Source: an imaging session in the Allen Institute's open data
# A middle depth of mouse visual cortex keeps up with fast motion while its neighbours fall quiet

When stripes race across a mouse's visual field, the main effect on this piece of primary visual cortex is to turn it down. A third to a half of the neurons drop below their activity on a blank screen. The cells 245 µm below the surface behave differently: a third of them respond strongly, many more strongly than to any slower motion. Just 34 µm deeper, 3% do so and most are suppressed.

The cells at 245 µm are also the most selective for direction, and they answer slow motion before the layers above. The mouse's own state sorts the column in another way. Movement quiets some cells at the top and excites most at the bottom, and in a resting mouse a moving pattern sets every depth pulsing about four times a second.

## The circuit and the experiment

In the textbook scheme, the visual thalamus drives layer 4 of primary visual cortex (V1). Layer 4 drives layer 2/3 above it, and both feed the output cells of layer 5. Local inhibitory neurons restrain each stage.

This session followed 3,447 neurons for an hour in one female mouse, nearly seven months old. The cells lay in eight stacked planes, each 400 µm wide, from 43 to 364 µm deep. They carried the calcium indicator jGCaMP8s, tethered to ribosomes to keep it in the cell body. Excitatory and inhibitory cells were both labelled and cannot be told apart here. Activity is given as the percentage change in fluorescence (ΔF/F).

Layers can only be inferred. The sparse plane at 43 µm looks like the lower edge of layer 1, and the planes at 77–157 µm like layer 2/3. Slightly smaller, crowded cell bodies at 245 and 279 µm suggest layer 4. Larger ones at 321 and 364 µm suggest the start of layer 5. These depths are shallower than the usual layer boundaries, so the names are provisional.

The mouse had no task or reward. It watched 1,095 drifting gratings, each lasting two seconds and moving in one of eight directions, with one-second gaps and 25 blank trials. Two blocks varied contrast from 5% to 80%. Two varied drift rate from 1 to 15 cycles per second (Hz), or 25 to 375 degrees per second. A six-minute grey screen divided the session. The mouse alternated three times between long rests and long spells of running at about 30 cm/s. It ran on three-quarters of the drift-rate trials and was still on three-quarters of the contrast trials.

## Fast motion drives a band with a sharp floor

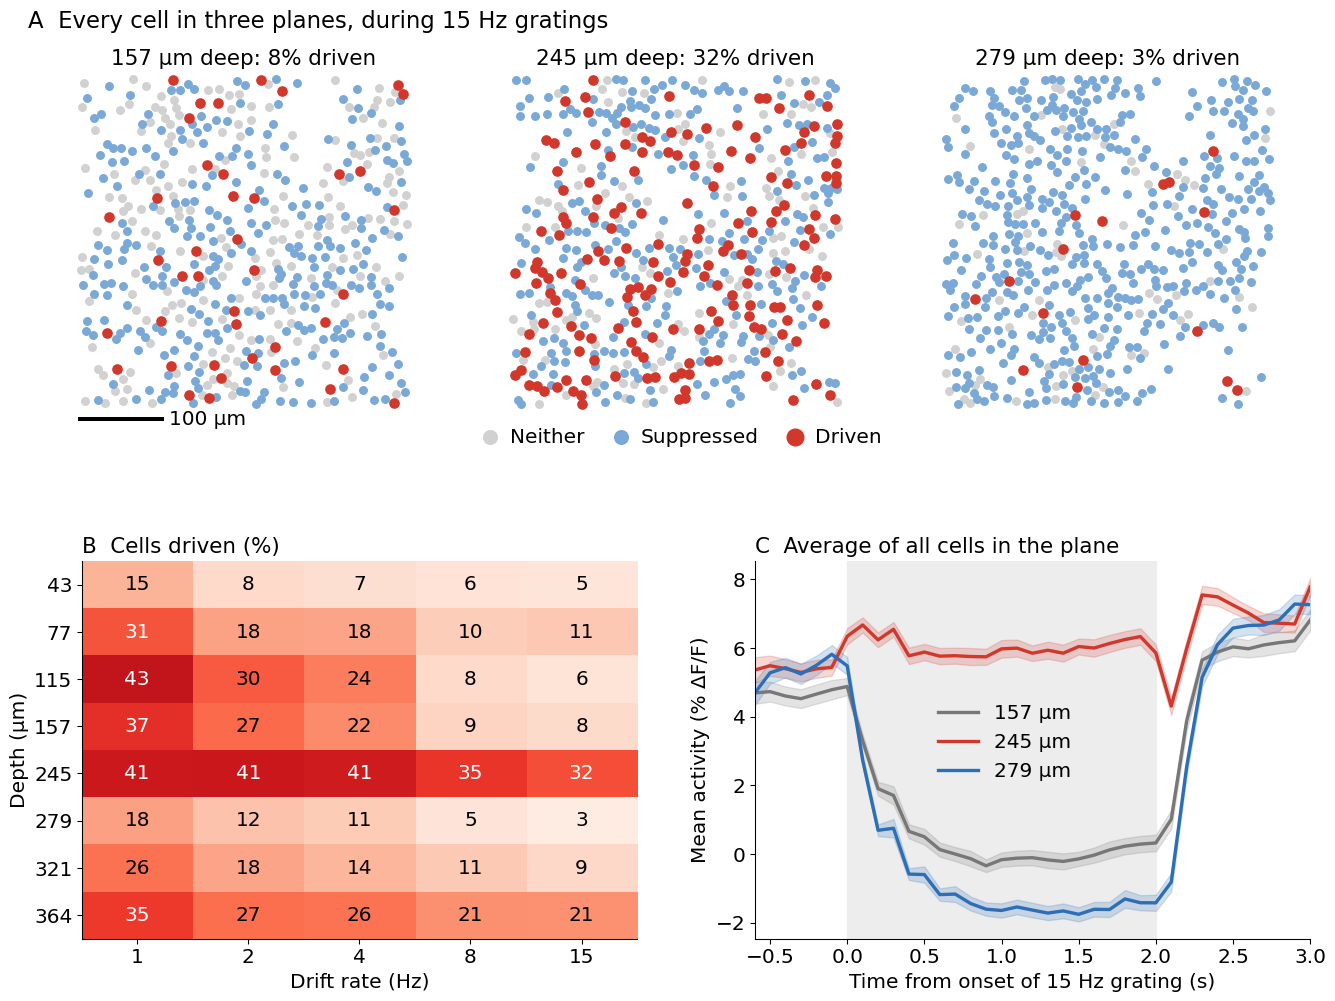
A cell counts as driven if its response to its best direction, measured on held-out trials, exceeded blank activity by two standard deviations. This picks out strong responses: a third of all cells passed at 1 Hz, when two-thirds had some reliable, tuned response.

At 1 Hz, the planes at 115, 157 and 245 µm were much alike, with 37–43% of cells driven. At 15 Hz they parted. The share fell to 6% at 115 µm and 8% at 157 µm, but held at 32% at 245 µm (175 of 555 cells). At 279 µm it was 3% (16 of 546). Among driven cells, 46% at 245 µm preferred 8 or 15 Hz, against 4% at 115 µm.

A second tier lay at 364 µm, where 21% were driven at 15 Hz. Counting weaker tuned responses, it was as well populated as the first (49% against 52% of cells, with 11% at 279 µm), but its signals were about a quarter the size.

The fast cells at 245 µm formed a sheet across the whole field, making up 25–36% of every quadrant. The sheet appeared in both drift-rate blocks, half an hour apart, and in both running and stillness. It remained among cells of matched noise, and when the glow of the surrounding tissue was fully subtracted. Its floor lies between 245 and 279 µm. Its thickness is unknown, because nothing was imaged between 157 and 245 µm.

Cells at 279 µm were harder to drive with any grating, but that is only part of the difference. Among cells picked for responding to slow gratings in separate blocks, those at 279 µm kept less than half of their response at 15 Hz. Those at 245 µm reached 158%.

In anaesthetised mice, V1 favours slower drift than its thalamic input does (Frontiers in Neuroscience, 2020; PMC7477338). A plausible explanation here is that the 245 µm cells receive fast thalamic input directly, and the next synapses filter much of it out. The deep tier may have thalamic input of its own. Why two neighbouring planes of similar small cells should differ so much is the main puzzle. One guess is that layer 4 has sublayers with different inputs; another is that its lower border falls between them.

## The rest of the column is pushed below its resting level

Mean activity across all cells was 6.5% ΔF/F on blank trials, 7.1% at 1 Hz and only 1.4% at 15 Hz. The fastest gratings significantly suppressed 50% of cells, and 85% at 279 µm, compared with 11% of cells at 1 Hz. Even within the fast sheet, 48% were suppressed, so the steady average of that plane hides two opposed populations.

Part of this drop is shared with the surrounding tissue. After that signal was fully subtracted, 39% of all cells still counted as suppressed; judged by inferred firing, 32% did. In both running and stillness, activity at 15 Hz also lay well below that during the long grey screen.

Activity was sparse to begin with. The median cell produced 2.3 large calcium transients a minute, each about 80% ΔF/F high and 0.27 s wide. The middle four-fifths of cells ranged from 0.3 to 7.3 a minute. Fast motion concentrated activity further. In the running mouse, the most active 5% of cells on a trial supplied 45–49% of the inferred firing with slow gratings, and 68% at 15 Hz.

With fast gratings, most planes rose slightly within the first tenth of a second and were below their starting level by about 200 ms. That sequence fits excitation overtaken by inhibition. Inhibitory cells may follow rapid input that most excitatory cells cannot, although a withdrawal of background excitation would look similar.

Quiet did not mean uninformed. At 15 Hz, 350 cells from the fast sheet identified the direction on virtually every held-out trial. The same number of cells scored 59–62% at 77–115 µm and 88% at 279 µm, where chance is 12.5%.

## The fast cells keep orientation but lose much of their direction preference

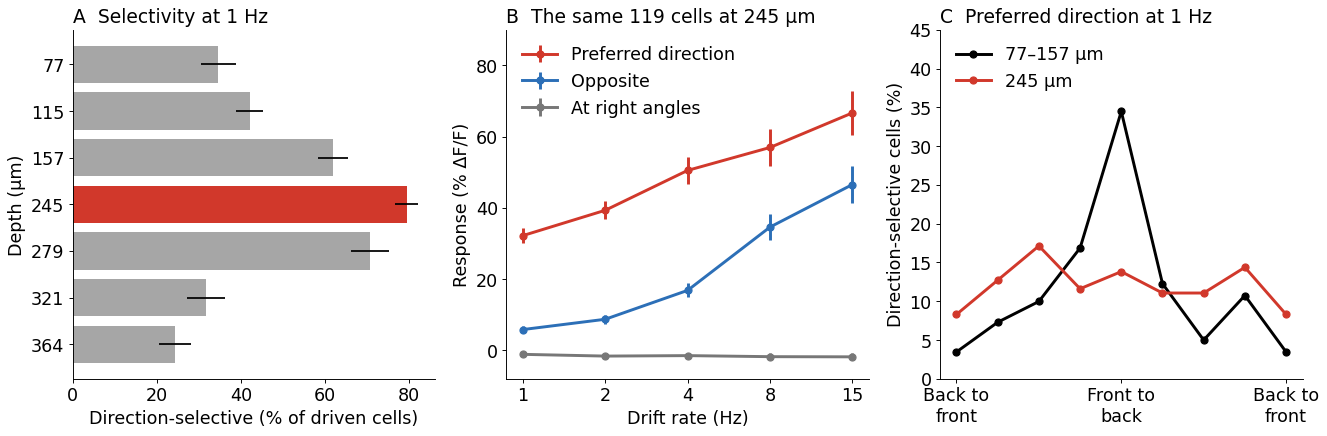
A direction-selective cell here responds at least three times more to one direction than to its opposite. At 1 Hz, this described 79% of driven cells at 245 µm and 71% at 279 µm. The share fell upward, to 35% at 77 µm, and downward, to 24% at 364 µm. The profile held among cells with responses of similar size, and in the still mouse, though the shares were then lower. Direction selectivity was therefore strongest at the presumed input stage and weaker in the layers it feeds.

Speed eroded it. Of 119 cells at 245 µm driven at both extremes, 77% were direction-selective at 1 Hz and 29% at 15 Hz. Their preferred response doubled, from 32% to 67% ΔF/F, but their response to the opposite direction grew eightfold, from 6% to 47%. Stripes at right angles evoked nothing at any speed. The cells thus remained exact about the tilt of the stripes while becoming vague about which way they moved. Saturation of the indicator may contribute, but even the weaker half of the cells fell from 82% to 46% selective. The screen draws 15 Hz motion in only four steps per cycle, but most of the loss was already present at 8 Hz.

Layer 4 is known to compute direction afresh from its thalamic inputs. One proposed mechanism combines a sustained and a transient input from neighbouring points in space, which coincide for only one direction (modelled in PLoS Computational Biology, 2020; PMC7605712). Such a difference in timing should work over a limited range of speeds, whereas the spatial layout that sets orientation works at all of them. The cells fit that account, though their inputs were not measured.

## The upper layers favour backward flow, most clearly during running

Direction-selective cells at 245 µm covered the compass fairly evenly. Those at 77–157 µm did not. At 1 Hz, with the mouse mostly running, 90 of 261 preferred front-to-back motion, the way the world slides past an advancing animal, and only 9 preferred the reverse. The direction names assume the Allen Institute's usual screen convention.

The bias was not confined to the top. In the running mouse, front-to-back motion raised mean activity 5.0 percentage points above the reverse at 77–157 µm, and about half as much deeper down. In the still mouse the margin was about 3 points throughout. Selective upper cells then had two favourites: 31 preferred front-to-back motion and 2 the reverse, but 38 preferred an oblique, forward direction.

The bias belonged to slow and moderate speeds. At 15 Hz, only 45 upper cells were direction-selective. Of these, 25 preferred roughly back-to-front motion and 4 roughly front-to-back, although the mean activity of the layer no longer differed between the two.

Other work describes a route that carries the retina's own direction signals through the thalamus to layer 2/3, bypassing layer 4 and favouring backward motion (Nature Communications, 2020; PMC7012930). That route is a plausible source. The upper layers may also simply amplify, during running, a bias that the whole column shares.

## Slow motion arrives in order, fast motion all at once

In the running mouse, driven cells at 245 µm reached a quarter of their early response about 49 ms after a 1–2 Hz grating appeared. Cells at 157, 115 and 77 µm followed at 67, 72 and 77 ms. The 18 ms lead over 157 µm (95% interval, 9–27 ms) is the firmest comparison, because those two planes were scanned at the same instant. Cells at 321 and 364 µm responded at about 55 and 60 ms, close behind the leaders. Cells at 279 µm seemed last, at about 100 ms, but that estimate is loose.

Cells at 245 µm also tracked individual stripes best. At 2 Hz, 54% of driven cells there rose and fell in step with the grating, against about a fifth at 77 µm.

Both results fit an input stage whose signals are pooled on their way upward, but the early deep responses do not fit a simple chain. Nor does fast motion. At 4–15 Hz, the driven cells from 77 to 364 µm reached the same mark within 49–60 ms, with no reliable order. The few upper cells that answer fast motion may have a direct input. These times are averages of calcium signals over many trials, and the differences are more trustworthy than the absolute values.

## Contrast changes which cells fire without raising the total

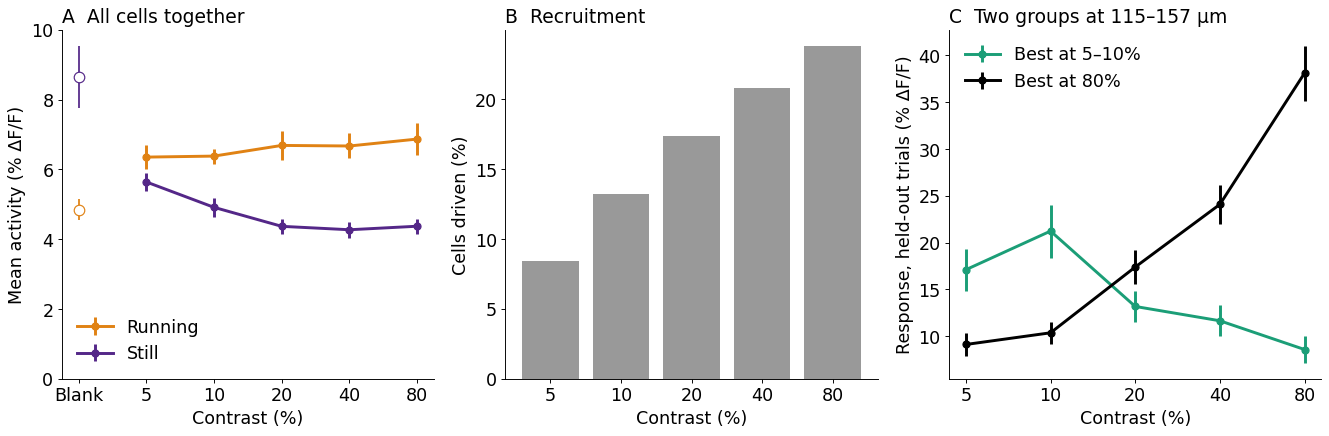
Raising contrast from 5% to 80% nearly tripled the share of driven cells, from 8% to 24%. Yet mean activity in the running mouse barely moved, from 6.4% to 6.9% ΔF/F, with no significant trend. In the still mouse it fell, from 5.6% to 4.4%. What the recruited cells gained, others lost.

Some of the losers were specialists in faint patterns. At 115–157 µm, 13% of driven cells (58 of 455) peaked at 20% contrast or less and lost over half their response at 80%, in both halves of the trials. The figure was 5% or less at 245, 321 and 364 µm, though the few driven cells at 279 µm resembled the upper ones. Faint gratings were well represented: at 5% contrast, the whole population identified the direction on 92% of held-out trials.

In the still mouse, blank trials produced more activity than any contrast did (8.6% ΔF/F). This may be a rebound from the preceding gratings, since stillness during the long grey screen gave only 4.9%.

Low-contrast cells in layer 2/3 are known. They have been linked to a handover between two kinds of inhibitory neuron: VIP cells, which release the circuit at low contrast, and somatostatin cells, which restrain it at high contrast (eLife, 2020; PMC7591255). Inhibition that grows with the input would also explain why the total does not rise.

## Movement shifts activity to deeper cells, starting just before the wheel turns

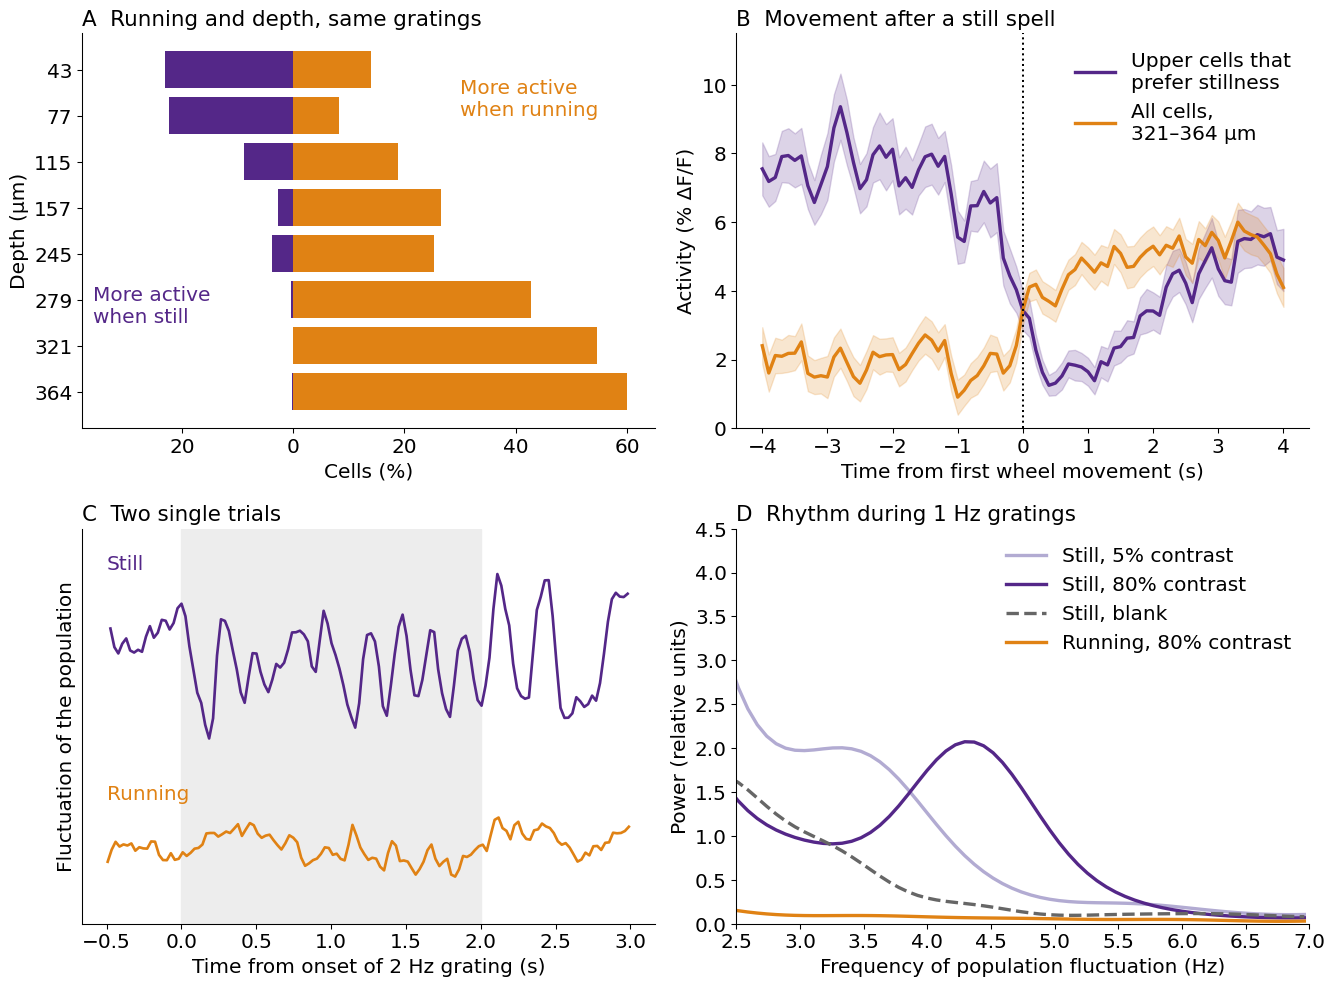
Running is usually said to boost V1. Here its effect depended on depth. For the same gratings, 57% of cells at 321–364 µm were more active during running, by at least 0.3 of their trial-to-trial standard deviation. Only one of 756 was less active. At 43–77 µm, 9% were more active and 22% less. The upper cells that preferred stillness produced 10 large transients a minute at rest and 2–3 during running, which a mere dimming of the image would hardly explain.

The gradient recurred in all three cycles of rest and running. Each cell's preference was similar in the first and last cycles (correlation about 0.7), which argues against drift. On the grey screen, the gap between top and bottom was about half as large, and running no longer boosted the middle depths. Part of the gradient therefore needs no pattern, and part concerns how cells answer one.

The switch did not need locomotion. The mouse moved the wheel 55 times after at least five seconds of stillness, and 43 of these movements were fidgets below 5 cm/s. The 166 upper cells that preferred stillness fell from 7.8% to 3.9% ΔF/F by the last quarter second before the wheel moved, and to 1.6% afterwards. Deep cells showed no clear advance change, then doubled their signal as the movement began. Fidgets alone gave nearly the same result.

One guess is that an arousal signal, perhaps acetylcholine or noradrenaline, reaches the cortex as the animal prepares to move. It could excite deep cells while recruiting inhibition near the surface. Face and pupil were not examined, so an earlier, unseen movement could account for the lead.

## In a resting mouse, gratings set off a rhythm

When the mouse was still, gratings made the whole column pulse at about 4–5 Hz. Power at 3.5–6 Hz was 15 times greater than during running. On 72% of still trials with at least 20% contrast, it exceeded a level reached on only 1% of running trials. Stillness alone brought mostly slower fluctuations: that level was reached on 1 of 11 blank trials and in 3% of a still stretch of grey screen, although the mouse may have been more alert then.

The rhythm did not copy the stripes, but its pace depended on them. With drift fixed at 1 Hz, 5% contrast gave slow fluctuations with no distinct peak. The peak lay at 4.0 Hz at 20% contrast and 4.4 Hz at 80%, and it rose in both contrast blocks. It approached 5 Hz with 4–8 Hz drift and dropped back to 3.9 Hz with 15 Hz drift, though these last values rest on few trials. Fast population fluctuations began to fade in the half second before a movement.

Brain motion is an unlikely source. Virtually all cells brightened and dimmed together, the fluctuations survived subtraction of the surrounding tissue, and they were weakest when the mouse ran.

Electrical recordings show a 3–6 Hz rhythm in V1 of immobile mice, proposed as a counterpart of the primate alpha rhythm (Neuron, 2019; PMC6367010). Familiar stimuli can evoke a similar one (Journal of Neuroscience, 2021; PMC8018737). A loop between thalamus and cortex, alternating inhibition and rebound, is a reasonable guess at the mechanism, with stronger drive shortening each pause. The rhythm left the message legible: in the still mouse, direction could be read almost without error at 20% contrast and above.

## What remains open

These are results from one column in one mouse, with one stripe width and no check on eye movements. Finer stripes might favour other depths, and a single session says nothing about learning. The sharpest open question is whether the cells at 245 and 279 µm are different cell types, or one type wired to different inputs.

